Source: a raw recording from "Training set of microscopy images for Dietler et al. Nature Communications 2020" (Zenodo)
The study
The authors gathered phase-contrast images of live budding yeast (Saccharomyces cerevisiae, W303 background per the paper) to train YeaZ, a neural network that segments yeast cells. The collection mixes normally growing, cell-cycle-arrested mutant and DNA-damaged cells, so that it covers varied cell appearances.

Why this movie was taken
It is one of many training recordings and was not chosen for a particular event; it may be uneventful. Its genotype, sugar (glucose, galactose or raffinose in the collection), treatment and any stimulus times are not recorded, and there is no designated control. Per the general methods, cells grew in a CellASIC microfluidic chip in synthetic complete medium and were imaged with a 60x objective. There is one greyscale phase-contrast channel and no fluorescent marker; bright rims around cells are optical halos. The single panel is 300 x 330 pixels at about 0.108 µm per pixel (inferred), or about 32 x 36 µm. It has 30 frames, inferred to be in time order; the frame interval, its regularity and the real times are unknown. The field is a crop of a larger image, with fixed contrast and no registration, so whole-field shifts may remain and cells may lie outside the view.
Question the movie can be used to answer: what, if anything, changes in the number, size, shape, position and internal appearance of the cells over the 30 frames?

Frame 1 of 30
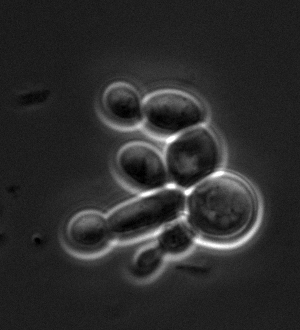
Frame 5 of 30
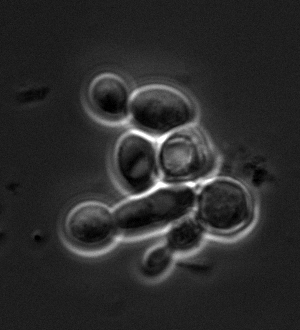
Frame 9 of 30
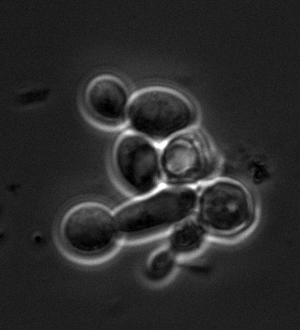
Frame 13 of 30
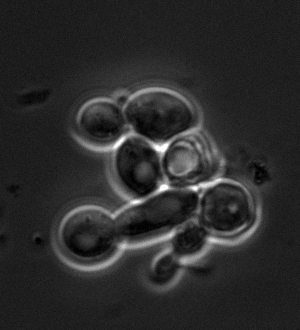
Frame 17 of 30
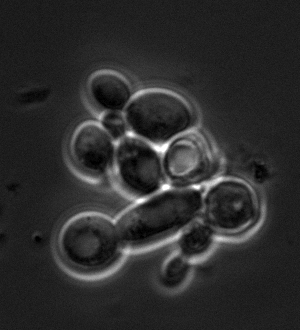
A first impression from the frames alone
Cell failure runs along a chain of touching cells, then stops. Seen: the two small lower bodies are crumpled and non-growing from frame 1. The large round cell touching the upper one ruptures between frames 1 and 2, and its vacuolated neighbour distorts by frame 5. All four failed or inert bodies touch in a chain, yet the elongated and middle cells, which also touch dead cells, keep growing. Inference: this could reflect lineage (shared age, damage or inherited wall defect), mechanical unloading after the first rupture, or released lytic contents. Survival of other contacts argues against a simple contact toxin and favours lineage or pre-existing weakness. Chance remains possible in one cluster.

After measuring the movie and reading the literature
Two touching yeast cells collapse; spread not shown
In one small yeast cluster two neighbouring cells suddenly collapse three frames apart beside two bodies that were already inert, and each collapse jerks its neighbours, but nothing here shows that one death causes the next and three other cells touching dead ones keep growing.

Whether death spreads between these cells is untested. It would need many clusters, pedigrees and a viability dye, and the one other movie opened has no deaths. The tests I could run do not support it: 2 of 5 cells that had a failed neighbour collapsed, against 0 of 2 that did not (p = 1.0).

The visible events are real. Two of seven initially intact bodies collapse, and two more are inert throughout (8-10 and 6-7 µm² to frame 30). Between frames 1 and 2 the largest cell falls from 42 to 23-29 µm² and darkens, and debris appears beside it. Its vacuolated neighbour grows, 26 to 30 µm², until frame 4; by frames 5-6 it is a bright, folded ghost of 20 µm². Background, sharpness and drift are steady and both changes persist, so 8-bit scaling, drift or focus did not produce them. Excerpting does limit the reading: the crop and the start of the file hide earlier deaths, lineage and possible outside neighbours, and a single focal plane makes area a proxy for volume. Frame times are unknown, so "three frames" has no duration.

"Runs along a chain" goes further than the film, since only two deaths are timed. In a hand-drawn contact graph four random bodies of nine are connected in 9.5-23% of draws; two random deaths each touch a dead body in 5-14% and are adjacent in 29-43%. The pattern was also noticed after the fact.

All three survivors touching dead bodies grow: 20 to 36 and 18 to 29 µm², and 3.6 to 5.5 µm in width. This argues against a strong contact poison but does not favour lineage over chance.

Collapses do jerk neighbours. The lower pair moves about 0.9 µm when the round cell deflates and the top oval cell 1.2 µm when its neighbour does, each the largest of its 29 steps. Other cells do not move at each event, and one top cell later shifts with no collapse. Mechanical coupling is seen at these two events; that it kills is not, and the second cell grew for three frames after the first rupture.

In the other crop 11 of 11 cells show no collapse over frames 1-11, not significantly different (p = 0.14). Most of them bud together near frames 12-14, hinting at arrest and release; here only the top cells bud then, so that context is inference.

The nearest opened paper, PMC8689514, shows W303 cells shrinking 25-28% at death. Left over is one adjacent pair. The source paper mentions only potentially sick cells (PMC7665014). I read this as individual collapse, clustered by chance or shared history.

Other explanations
1. Shared lineage or inherited weakness (about 35%, overlaps the chosen reading). For: microcolony neighbours are usually kin; L1/L2 look like an attached pair. Against: no pedigree on film; survivors are probably kin too, so survival of contacts does not favour lineage.
2. Mechanical trigger from R's collapse (about 15%). For: L1/L2 and F make their largest step of 29 then, and C's contour towards R goes from 24 to 28 px that frame (frame drift of about 1 px not removed). Against: C keeps growing three more frames; B and D do not move at R's collapse; E, touching R, survives; C's central bright vacuole was visible before R failed.
3. Released lytic contents (about 7%). For: debris lies beside R and C from frame 2. Against: medium flow is expected in this chip; E touches R and L1 yet grows. C's outer flank faces the debris more than E does, so not excluded.
4. Common insult such as light, osmotic shock or loading damage (about 20%, overlaps). For: early clustering in time. Against: 11 of 11 cells in the other crop unaffected, though 2/7 against 0/11 is not significant (exact p = 0.14).
5. Focus, drift, splice or crop artefact as the cause of the two collapses (below 2%): checks.

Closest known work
Nearest, PMC8689514 (opened in passages): W303 and BY4741 cells shrink about 25-28% in area on death, coinciding with propidium iodide staining; it also notes vacuole rupture at death in ageing cells. Same: abrupt shrinkage in W303 under phase contrast. Differs: stationary phase on agarose, no analysis of neighbours in the passages read; here R loses 30-45% and C about a third. Left as new: only that two touching cells collapse three frames apart and jerk attached neighbours, in one cluster.
PMC6386581 (opened in passages): overgrown G1-arrested yeast become dilute and lose function; relevant to the large R; no spontaneous lysis chain in the passages read.
PMC6230929 (abstract only): photo-oxidation permeabilises yeast and suddenly expels content; similar ejection, different cause.
PMC6299096 (abstract only): in a colon cancer line sister fates are similar and not due to proximity; same question, other organism.
Searches for contact- or neighbour-dependent death in yeast found no match.

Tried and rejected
- First star-contour script handled A poorly (outline failed at frame 5); A's growth is not used. The second repeated each fit from nine seeds for B, C, D, R, L1 and L2.
- E was measured by width; one of three widths at frame 30 (3.29 µm) failed.
- C's area at frames 18-22 and R's at frames 2-4 switch between nested contours; not read as biology.
- Contacts drawn by eye, so four graph variants were run.
- Exposed-versus-unexposed hazard (p = 1.0) and between-crop death rate (p = 0.14): both uninformative.
- "Cells in both crops bud together" is narrowed: in the other crop most cells bud at about frames 12-14; in this one new buds appear only at the top cells at frames 13-15, and E/F do not visibly bud (movie sheets).
- A also shifts at frames 11-14 with no collapse, so movement alone does not mark a death.
- Template tracking of R broke at its collapse (minimum score 0.48); R's step is not used.
- Background in the lower-left box rises after frame 15; not used.
- Bystander-killing and sporulation-lysis searches: nothing comparable.

